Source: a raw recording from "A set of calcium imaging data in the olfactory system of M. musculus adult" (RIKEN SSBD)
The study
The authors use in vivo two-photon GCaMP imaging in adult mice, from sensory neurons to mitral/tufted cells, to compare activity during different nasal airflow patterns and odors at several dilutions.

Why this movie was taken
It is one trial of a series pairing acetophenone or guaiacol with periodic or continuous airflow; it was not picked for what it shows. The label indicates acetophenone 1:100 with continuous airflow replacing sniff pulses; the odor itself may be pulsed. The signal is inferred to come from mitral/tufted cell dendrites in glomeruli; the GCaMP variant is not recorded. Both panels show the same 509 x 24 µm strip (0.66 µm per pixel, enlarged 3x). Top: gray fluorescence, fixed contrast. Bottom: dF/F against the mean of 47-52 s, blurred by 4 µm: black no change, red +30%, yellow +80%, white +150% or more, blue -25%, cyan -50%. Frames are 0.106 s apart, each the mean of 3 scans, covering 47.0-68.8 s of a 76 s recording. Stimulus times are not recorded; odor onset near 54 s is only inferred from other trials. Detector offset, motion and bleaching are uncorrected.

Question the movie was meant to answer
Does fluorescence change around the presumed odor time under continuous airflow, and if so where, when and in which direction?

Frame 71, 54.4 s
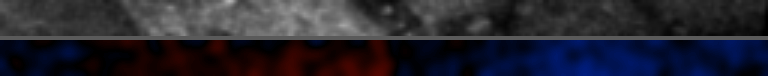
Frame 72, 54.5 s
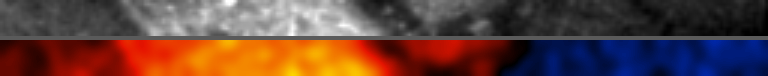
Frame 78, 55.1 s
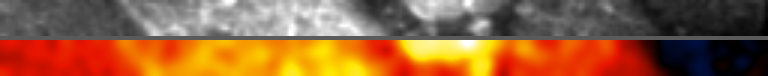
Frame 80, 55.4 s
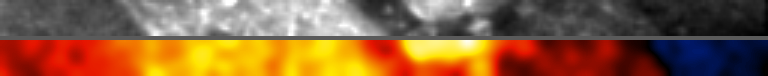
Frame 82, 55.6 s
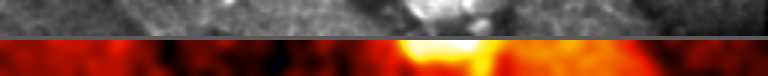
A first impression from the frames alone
One glomerular region switches from suppressed to excited during the same pulse train. Seen: the far end is below baseline at 54.4-54.5 s and again at 55.1-55.4 s, then is raised at 57.6-60.0 s and at 60.7 s. Measured values in the notes go from about -11% to peaks near +20% while the small tuft and wider region weaken over the same beats. Inference: inhibition from adapting neighbours may fade and release this region, or a low-affinity or slowly accumulating sensory input may build up. Background does not predict a sign change within one stimulus.

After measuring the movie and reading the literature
Region silenced by odor, then excited, beat by beat
In a mouse olfactory bulb, one patch of output-neuron tissue dims for about the first second of a pulsing odor, then brightens and stays bright for several seconds after the odor ends; this happened in 3 of 3 acetophenone trials and 0 of 3 trials of a different, more dilute odor, all from the same field of view.

The far end of this strip, probably one glomerulus (inferred), changes sign within one acetophenone stimulus: 3 of 3 acetophenone trials, 0 of 3 guaiacol trials, one field. What decides the cause could not be tested: input imaging, GABA block, matched dilutions, a structural channel.

Seen: as the large neighbouring region lights up, the patch dims to about -12%; a second dip follows on the next beat, and from about 1 s it rises with 0.6 s pulses to peaks near +20%, then plateaus. Troughs rise with peaks. When the odor ends and the big region falls below baseline, the patch steps up again in 3 of 3 and decays over 4-5 s. Guaiacol gives the first dimming in 3 of 3, then a patch held at -6 to -8% under continuous airflow and near -2% under periodic airflow.

Processing is an unlikely source. Averaging three scans and a 4 micron blur cannot produce a change of sign over seconds across a whole region; the less blurred grey panel agrees. Baseline choice shifts all beats together. The excerpt covers the stimulus and about 8 s after it. Bleed from neighbours would make the first beat the brightest, and it is the darkest; only the post-odor level in 147 could be matched by bleed. Lateral shifts are half a pixel or less in all six movies. Small depth changes remain possible.

The first reader offered two causes. Release from fading neighbours is weak as the sole one: in 147 the big region is flat from beat 2 while the patch climbs, and in 149 the neighbours fade while the patch sinks. Yet the big region stays strong in guaiacol, wide and tuft fade in every trial, and the step at odor end looks like release. So I favour two processes, fast inhibition in both odors and a slower excitation under acetophenone 1:100, with release adding to it. Growing excitation and fading inhibition over fixed excitation are not separable here. Odor and dilution differ together.

Against a tidy account: 145 peaks at beat 6 and then sags; 149 drifts up to +8.9% after the odor; in periodic trials airflow rhythm blurs the dip's onset.

Nearest in print is PMC8059884: facilitating, slow and suppressed mitral/tufted responses over successive inhalations, largely mirrored in glutamate input. PMC11908152 models suppressed-to-excited across concentrations. What is left is the within-stimulus inversion by beat number, a combination of known parts. The source paper could not be read. The decisive test is both odors at matched dilutions with glutamate or axon-terminal imaging, with and without GABA blockers.

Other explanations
1. Disinhibition by adapting neighbours alone (about 12%). For: in 146 rho is about -0.8 with wide, tuft and big over 10 beats, but two monotonic trends correlate anyway; in 145 it is -0.53 to -0.65, in 147 -0.76 (wide), -0.83 (tuft), -0.39 (big). Against: in 149 the correlation is reversed (+0.76 to +0.82): neighbours fade and the far end sinks. Not excluded: in guaiacol the big region stays high (+62 to +70%) and could hold the patch down, so release from it remains a contributor.
2. Adapting inhibition over a fixed excitation (about 15%): cannot be separated from growing excitation in this signal. Guaiacol suppression does not fade in 149 or 150.
3. Post-inhibitory rebound alone (about 5%): the rise comes during the odor. A late, smaller rise follows guaiacol in 1 of 3 (149), so some rebound is possible.
4. Stray light from neighbours (under 4%): a single source scaled to the late level predicts +14 to +91% in the first 0.7 s in 3 of 3 acetophenone trials; -6 to -12% is observed. After the odor it predicts negative values in 146 and 145 against +12 to +13; in 147 wide-region bleed (+11.4) could match the observed +13.9. My earlier three-source fit is unstable: it predicted -41% for 152 against -6% observed, so I do not rely on it. Some bleed into pulse amplitude is possible.
5. Motion (lateral under 2%, depth about 3%): high-passed landmark shifts are 0-0.5 px in all six trials; a 3 px shift would make at most about +/-10%. Depth shift is not strictly excluded.
6. Blood-volume darkening for the dip (under 3%): onset too fast by general knowledge.
7. Bleaching: wrong sign for the rise; signal returns to about 0.

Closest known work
Nearest: PMC8059884 (passages read): glutamate and calcium imaging on mitral/tufted dendrites over repeated inhalations; adapting, facilitating, slow and suppressive responses, biphasic glutamate responses in 3.5% (26/748) of glomerulus-odor pairs, slowly increasing responses recruited in weakly responsive glomeruli at high concentration. Left as new: suppressed first, excited later, in a fixed beat order, outlasting the odor, in one region under one odor/dilution; not described in the passages read.
PMC8578712 (passages read): suppressive mitral/tufted responses survive GABA-B block, vanish with glutamate blockers; no sign switch in the passages.
PMC11908152 (passages read): model glomeruli change from suppressed to excited across concentrations, not within one stimulus.
PMC4219419 (passages read): slow-rising, persistent and off-responses of mitral cells in long odors; no switch in the passages.
PMC3610170 (passages read): sniff-modulated dynamics; no switch in the passages.
PMC4585128 (abstract opening only, search results): habituation, opposite direction.

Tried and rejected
Single-source bleed (rejected for the early dip in 3 of 3, for the post-odor level in 2 of 3). Three-source fit (unstable, not relied on). Landmark registration raw (early fits up to 1.5 px, contaminated by the neighbour) and high-passed (0-0.5 px). Neighbour adaptation as sole cause (disfavoured). Chance fluctuation (baseline 6-frame means within about +/-3%). First registration run failed on a software argument. A guaiacol-trained neighbour fit was not used because its regressors are collinear.

